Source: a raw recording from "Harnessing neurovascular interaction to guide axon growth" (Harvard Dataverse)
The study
The authors grow microvessels from human brain endothelial cells (hCMEC/D3, unlabelled) and GFP-labelled human brain pericytes in collagen/hyaluronan hydrogels inside microfluidic devices, as scaffolds for spinal cord repair. No neurons or axons are described in this assay.

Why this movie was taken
It is one of many stage positions recorded for the barrier assay, in which 4-kDa FITC-dextran is perfused through the gel, outside the vessels. This gel is named high-hyaluronan and static (read as grown without flow), with no thrombin named; other recordings add 10 U/mL thrombin as the barrier-disrupting control, but are not matched pairs. Culture day is 5 per the paper. Grey is 488 nm fluorescence: GFP and dextran share this one channel, so they cannot be separated by colour. Single confocal plane, 39 frames, 92.6 s apart, 0 to 58.7 min; 0.82 µm per pixel. Time 0 is the first frame; perfusion onset and pump rate are unrecorded. Images are smoothed, shrunk and shown at one fixed contrast (gamma 0.7), and are not registered, so gel or focus drift can move cells or take them out of the plane. The field was not chosen for content and need not contain a lumen; it may overlap others from the same device.

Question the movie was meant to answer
How does dextran fluorescence change over time outside and inside any microvessel lumens in this plane?

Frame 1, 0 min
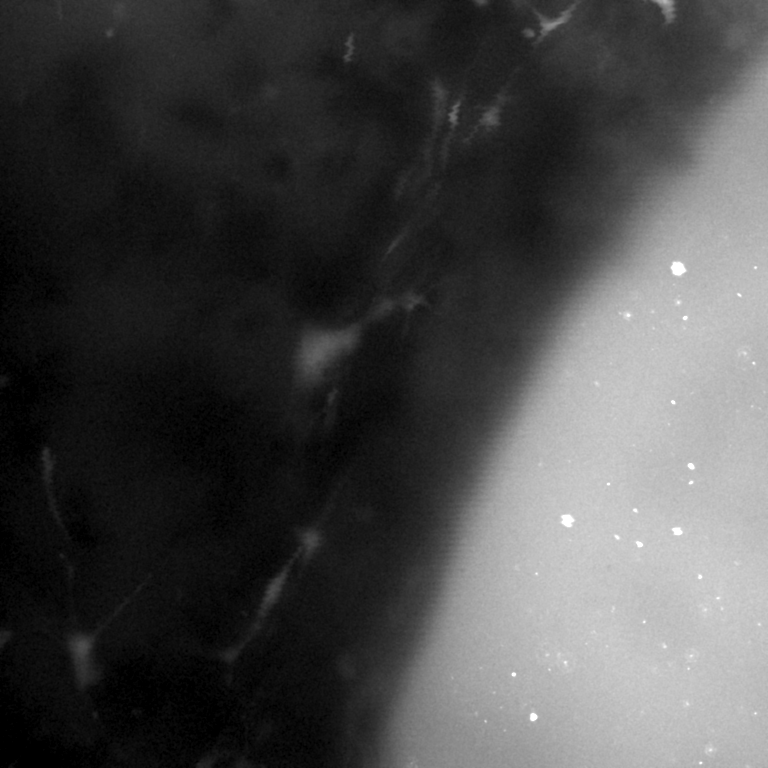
The system is a model of brain microvasculature. Human brain endothelial cells are meant to assemble into lumen-bearing tubes within a collagen/hyaluronan gel, while pericytes settle along them and, in brain capillaries, help stabilise the vessel and support its tight junctions. A 4-kDa dextran is small enough to diffuse readily through hydrated gel, so the assay asks whether an endothelial wall holds it back: a sealed lumen should stay darker than the gel around it, and a leaky one should fill.

At this first time point the tracer appears to be already present but largely confined to one side. A uniformly bright compartment, free of recognisable cells, meets a dark, cell-containing region along a smooth, blurred border. It is hundreds of micrometres wide, far larger than a capillary lumen, so it is probably dextran solution beside the gel, and its bright specks may be dye aggregates or debris. The dark side is probably gel that little dextran has entered. There, spindle-shaped and branched cells with thin processes, most likely GFP pericytes, form a loose, roughly aligned chain that may follow an unlabelled vessel. No lumen can be identified, and with dextran scarce around these cells, their barrier has not yet been tested.

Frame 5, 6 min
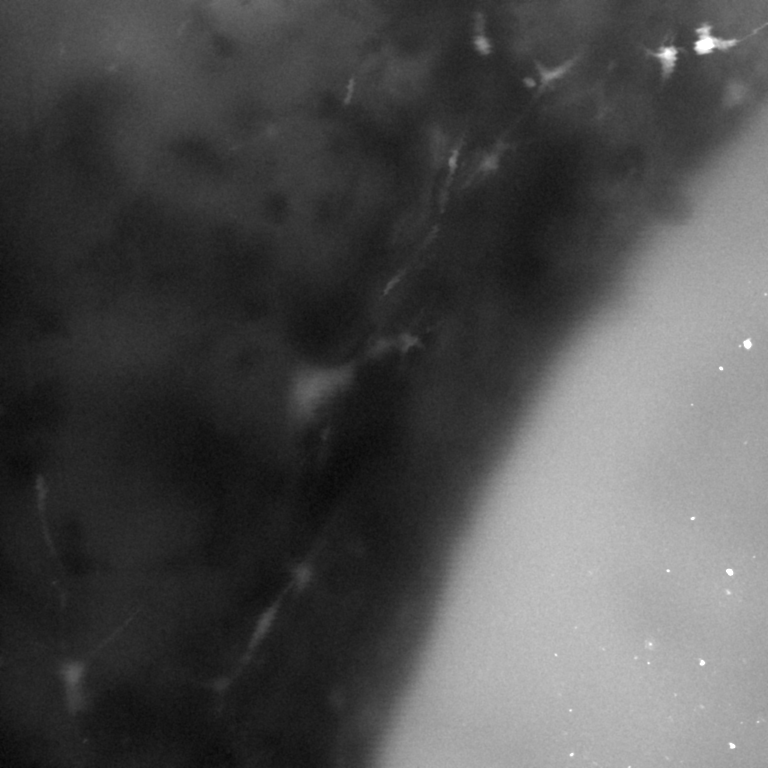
Dextran is reaching the gel interior: away from the fluid the signal roughly triples in these 6 min, while a belt about 100 µm inside the border gains only about half. In the lower gel this reverses the starting order. The belt was at first brighter than the interior, probably from glow of the nearby fluid, and the interior overtakes it at about 3-5 min. Simple diffusion across that border should fill the belt first, so the tracer probably arrives by another route, such as from above or below the plane or another side of the gel. Out-of-focus light could also contribute. The fluid compartment dims by about a seventh meanwhile, so brighter illumination is an unlikely cause.

The border itself moves with the pericytes by tens of micrometres, so it marks the gel edge shifting, not a dextran front. Cells farther along the chain move less than those at its leading end, suggesting that the gel is compressing slightly or tilting as well as drifting. The pericytes keep their shapes and order, so they are carried passively. Specks beyond the border rearrange in every frame, supporting free fluid there.

Dark patches stand out in the brightening gel, one beside the large central pericyte. They could be cells or lumens excluding dextran, or uneven gel; no vessel wall is resolved.

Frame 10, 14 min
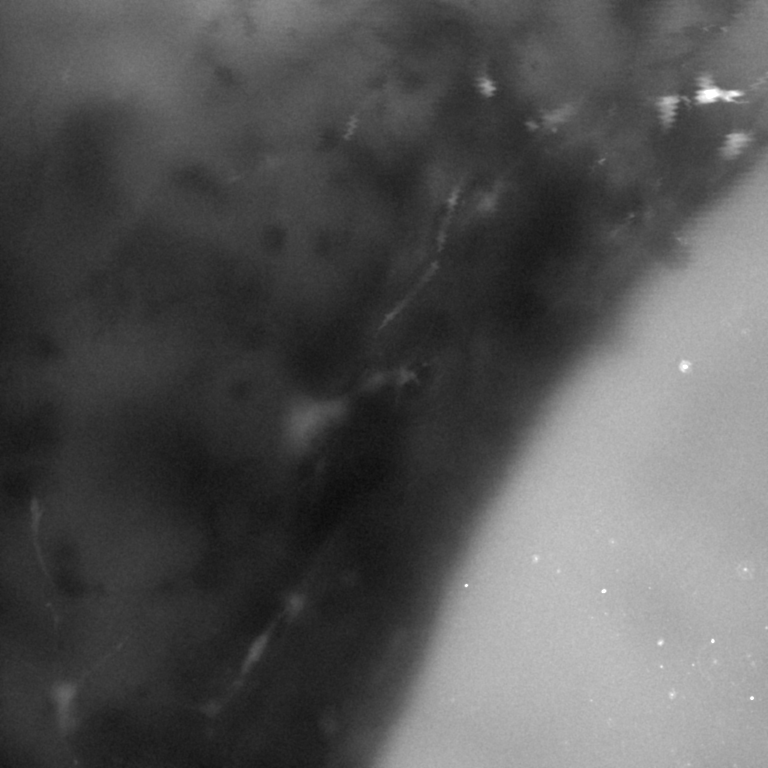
Dextran keeps building up inside the gel: the interior signal rises by about another half, most strongly far from the fluid. The fluid reverses course, dimming until about 8 min and then recovering to its 6-min level, so its own supply is not constant. The belt inside the border is still comparatively dark. In open gel, a 4-kDa dextran would be expected to spread a few hundred micrometres in these 8 min, so this strengthens the case for another entry route. Tracer crossing may be hindered at this edge, perhaps by dense matrix or a cell layer, though neither is visible.

As the gel brightens, several small, roundish dark spots stand out and move with it. Unlabelled endothelial cells excluding dextran would look like this, as would small lumens; without walls, sealing cannot be judged.

The pericytes are again carried with the gel edge, farthest near the chain's leading end. There, one cell brightens and fine fragments appear while other processes blur, so tissue is probably tilting through focus. Their comb-like outlines are a scanning effect, not new protrusions.

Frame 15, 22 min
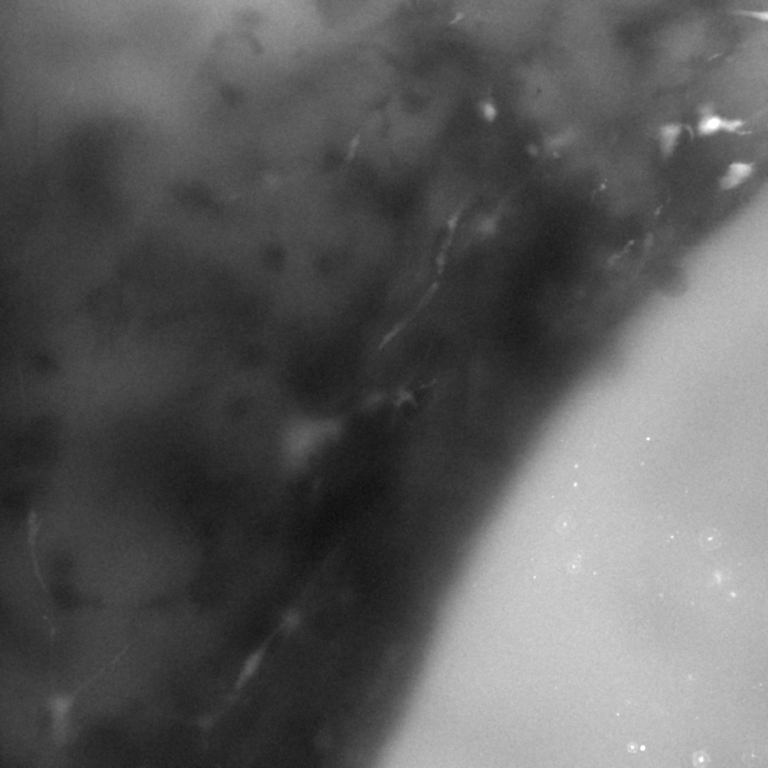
Dextran continues to accumulate in the gel interior, by about a quarter over these 8 min and so more slowly than before. The interior far from the fluid still gains most. The fluid also brightens, by about a tenth, continuing its recovery, and the belt inside the border stays darkest. The tracer is therefore still far from evening out across this edge, which fits hindered entry here or supply from another side, though neither is shown directly.

The dark, rounded and elongated patches keep their places among the pericytes and stay darker than the brightening gel. They are probably unlabelled cells, but uneven matrix or small lumens remain possible. A rounded, dark knob on the gel edge, carried along with it, may likewise be a cell or matrix fragment excluding dextran.

The gel keeps sliding, by about 20 µm at the chain's leading end and under 10 µm at its far end, and it slows steadily from frame to frame. The pericytes hold their shapes, and another bright process is carried into view at the field's edge. Their comb-like outlines have smoothed out, supporting a scanning effect. With no lumen wall resolved, barrier function remains untested.

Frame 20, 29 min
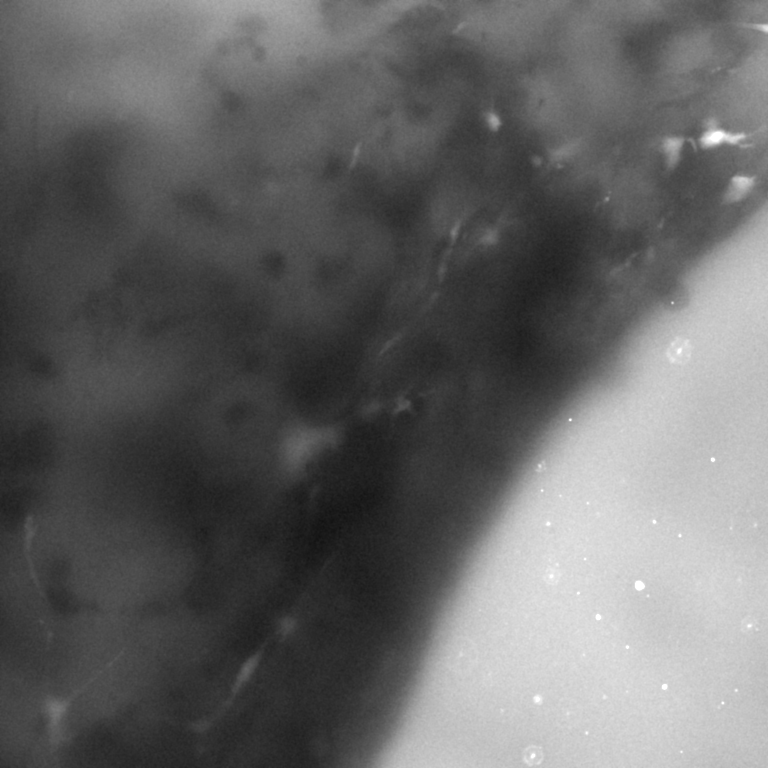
The gel interior is still gaining dextran, by about 15% over these 7 min, though more slowly than before. The fluid beside it brightens by a similar fraction, faster from about 26 min on. The gel and the clearer pericytes brighten too, so this field alone cannot exclude stronger illumination. Fluid at a neighbouring position of the same series brightens only about 5% over the same interval, however, so more tracer reaching this fluid is the likelier cause if both were imaged in one cycle. The belt inside the border stays darkest. The absolute gap between fluid and gel widens, but their ratio hardly changes, so the wider gap adds no evidence for hindered entry.

The gel's slide is slowing: the edge knob and nearby pericytes move together by roughly ten micrometres, in ever smaller steps, while cells at the far end of the chain barely shift. The large pericyte's long process fades and blurs without shortening, and others sharpen, so tissue is probably still tilting through focus rather than cells retracting. The dark rounded spots brighten only in parallel with the gel and remain clearly darker than it, as expected of intact cells excluding dextran under some out-of-focus light, but no lumen wall is visible.

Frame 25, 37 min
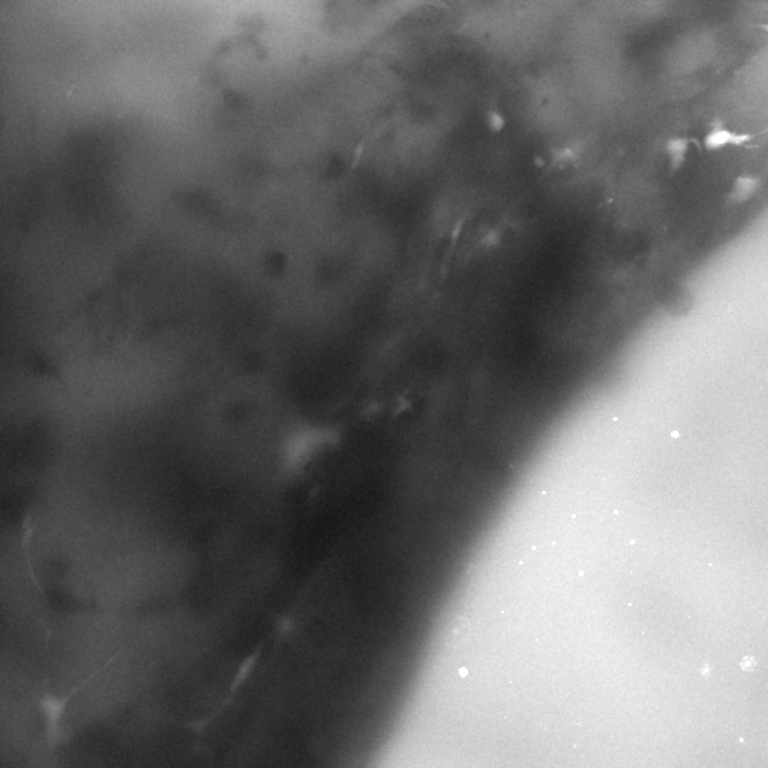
Dextran keeps rising in the fluid beside the gel, steadily and by about a tenth, while the gel interior gains a little less and the belt inside the border stays darkest. Some pericytes brighten by a similar fraction and others dim as focus changes, so they are a poor check on illumination. Fluid at a neighbouring position of the same series gains only about 2%, so more tracer is probably reaching the fluid here. In open gel, a 4-kDa dextran should cross this belt within minutes, so its weak response again fits hindered entry or low dye retention, which this channel cannot tell apart.

The gel has almost settled: the edge knob and nearby pericytes shift only a few micrometres. Processes in the middle of the chain fade while a cell nearer its leading end sharpens, so tissue is still passing through focus, with no clear sign of cell migration.

Deep in the gel, dark spots now form a clearer arc around a patch as bright as its surroundings. Unlabelled cells could be grouped around matrix or around a dextran-filled lumen; without a closed wall, leakiness cannot be inferred.

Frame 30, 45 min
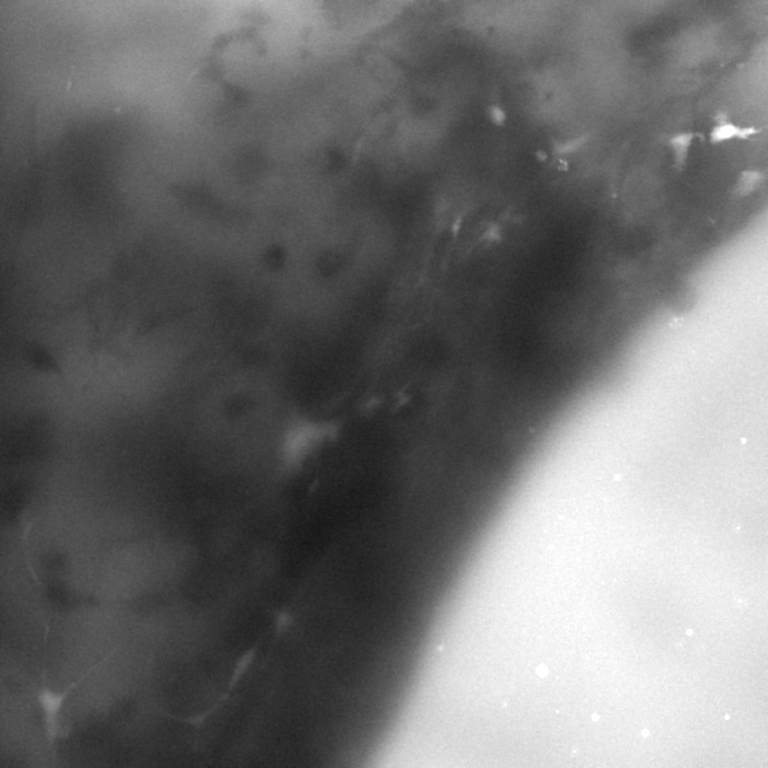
The fluid beside the gel keeps gaining dextran through this interval, by just under a tenth, while the gel interior gains slightly and levels off. The belt inside the border stays darkest. The fluid-to-gel ratio barely changes, so the evidence for hindered entry is no stronger than before, and low dye retention remains possible. Several specks drift as a loose group through the fluid from about 40 min, tens of micrometres per frame and against the gel's own motion. This suggests slow flow or convection, which could be bringing in fresher dextran.

The gel has reversed direction: the pericytes and edge knob now creep back by several micrometres, by similar amounts at both ends of the chain. Neighbouring positions in the same series reverse together by a similar distance, so shared stage or device drift is likelier than elastic recoil of this gel. Fine pericyte processes deep in the gel fade while nearby rounded dark spots sharpen, as expected if the plane passes from pericytes to unlabelled cells. Beside one leading pericyte, a granular cluster becomes distinct, more like clumped debris than a cell process. The dark spots and the arc remain darker than the gel, but no lumen wall has come into view, so barrier function is still untested.

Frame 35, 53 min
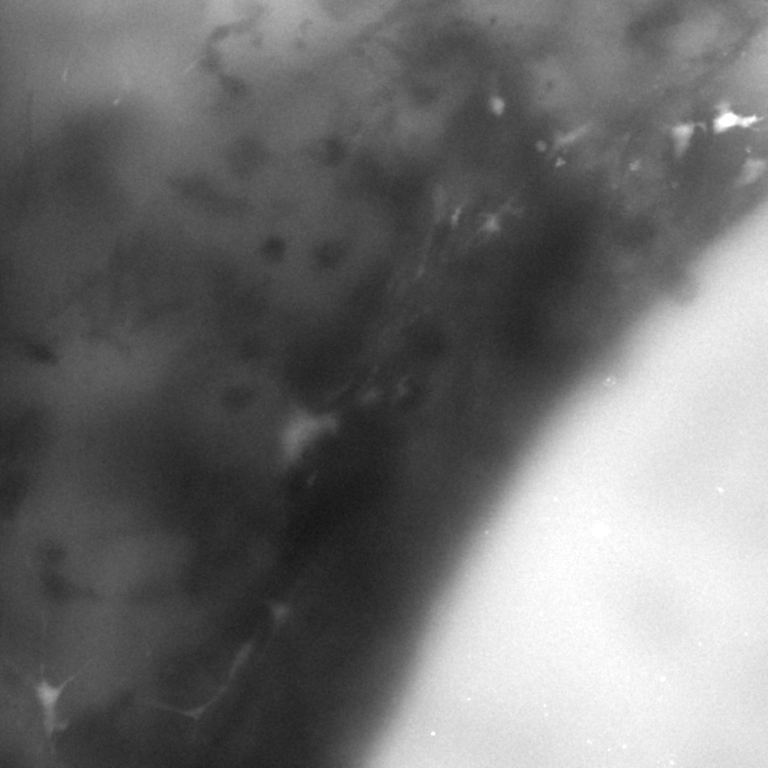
The dextran distribution is close to steady over this interval: the gel interior gains almost nothing, the belt inside the border stays dark, and the fluid, already near the top of the display range, shows no clear further rise. A gap this persistent more than 50 min into the recording still fits hindered entry or low dye retention in the gel.

The gel keeps creeping back by roughly ten micrometres or less, carrying the pericytes and edge knob together. Near the far end of the chain, one pericyte shows more short processes around its body while its longer process and a neighbouring cell's body fade, so the plane is probably shifting through the cells rather than the cells remodelling. The dark arc deep in the gel sharpens into a beaded, cord-like line, plausibly unlabelled endothelial cells, but it encloses no resolvable lumen.

A second granular cluster appears among the leading pericytes at about 48 min and remains in view, shifting by roughly ten micrometres relative to the cells. It resembles defocused clusters passing through the fluid, so it is more likely a loose particle than a pericyte fragment.

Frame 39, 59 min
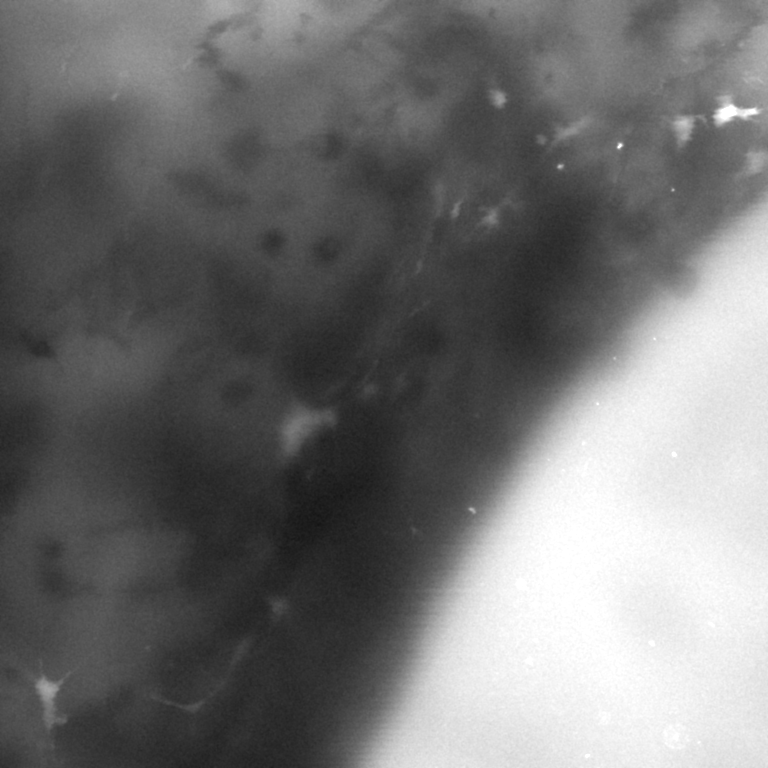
The gel ends the recording still holding much less tracer signal than the fluid beside it. Its interior no longer brightens and the belt inside the border stays dark, while the fluid gains about another 3%; its brightest parts now reach the display limit, so that gain is a minimum. This near-steady difference cannot separate hindered entry from low dye retention or fluorescence reaching the plane from nearby fluid.

Among the leading pericytes, three granular spots sharpen into compact points. At least two shift relative to the cells before coming nearly to rest, so they are probably particles settling or coming into focus. Their presence over gel hints at fluid above it, a possible tracer route.

The pericytes and edge knob move together by only several micrometres, still backward, without evident remodelling. The dark spots and cord stay darker than the gel around them, but no closed lumen is resolved, so this field leaves barrier function untested.

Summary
In this model, human brain endothelial cells should line tubes in a collagen/hyaluronan gel while pericytes settle along them, and a sealed endothelium should keep 4-kDa dextran outside. At 0 min the tracer already fills a probable fluid compartment beside dark gel holding a chain of spindle-shaped and branched cells, most likely GFP pericytes. By about 5 min the lower gel interior has overtaken a belt about 100 µm inside the border, so dextran probably arrives by another route, perhaps from above or below. The interior makes about 70% of its rise by 22 min and 85% by 29 min, and is level by 45 min. The fluid dims by nearly a fifth until about 8 min, then brightens, faster from about 26 min, and slows after 45 min. Meanwhile the gel carries the pericytes passively, decelerating from the start, nearly stopping by 29-37 min, then creeping partly back by 59 min. Pericyte processes fade or sharpen as the plane shifts, without clear migration or remodelling. Dark spots, possibly unlabelled endothelial cells, stay darker than the gel throughout.

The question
This movie answers the question partly. Outside any vessels, dextran signal rises in the gel interior along a decelerating curve that levels by about 45 min (compare 0, 14, 29 and 45 min); a neighbouring position of the same series fills with much the same timing. In the adjoining fluid it falls until about 8 min, then rises to the end, only slightly after 45 min, with the brightest parts clipped by 59 min (0, 8, 29, 45 and 59 min). The belt inside the border remains darkest once the interior has filled past it. Inside lumens, it gives no answer: no closed endothelial wall is resolved in any frame. The dark spots brighten in parallel with the gel while staying about a third darker, as intact cells would under out-of-focus light. Similar dark bodies also persist in a thrombin-treated recording, so they do not report a barrier. The movie cannot show whether these vessels are tight or leaky. Focus drift, out-of-focus light and the shared GFP channel also limit quantification.

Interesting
1. A belt about 100 µm inside the gel border stays darker than the interior, although it lies closer to the dextran-rich fluid. Matrix compacted by cells, or a cell layer, could hinder entry; uneven depth or dye retention could look similar. The pattern is clear, its cause uncertain. Z-stacks, FRAP in both regions and cell-free gels would test this.

2. Rounded dark spots form an arc, and by 53-59 min part of it appears as a beaded cord. This could be an endothelial cord before lumen opening, or a lumen wall cut obliquely. Neighbouring positions show dark, branched and elongated bodies that are plainly cell-shaped, giving moderate confidence in cells but low in a vessel. CD31 and nuclear staining with z-stacks would decide.

3. The gel slides by about 50-95 µm, farthest at the leading end, slows, then moves back by about 15 µm, carrying the pericytes. Neighbouring positions slide the same way by only about 20-40 µm and return by a similar 10-20 µm. Stage or device drift therefore probably explains the return and part of the slide, while the excess, uneven slide here may be viscoelastic or poroelastic relaxation at the gel edge, which would strain the cells. I am confident of the movement, less so of its cause. Embedded beads, a device-fixed reference, logged pressure and cell-free gels would separate these.

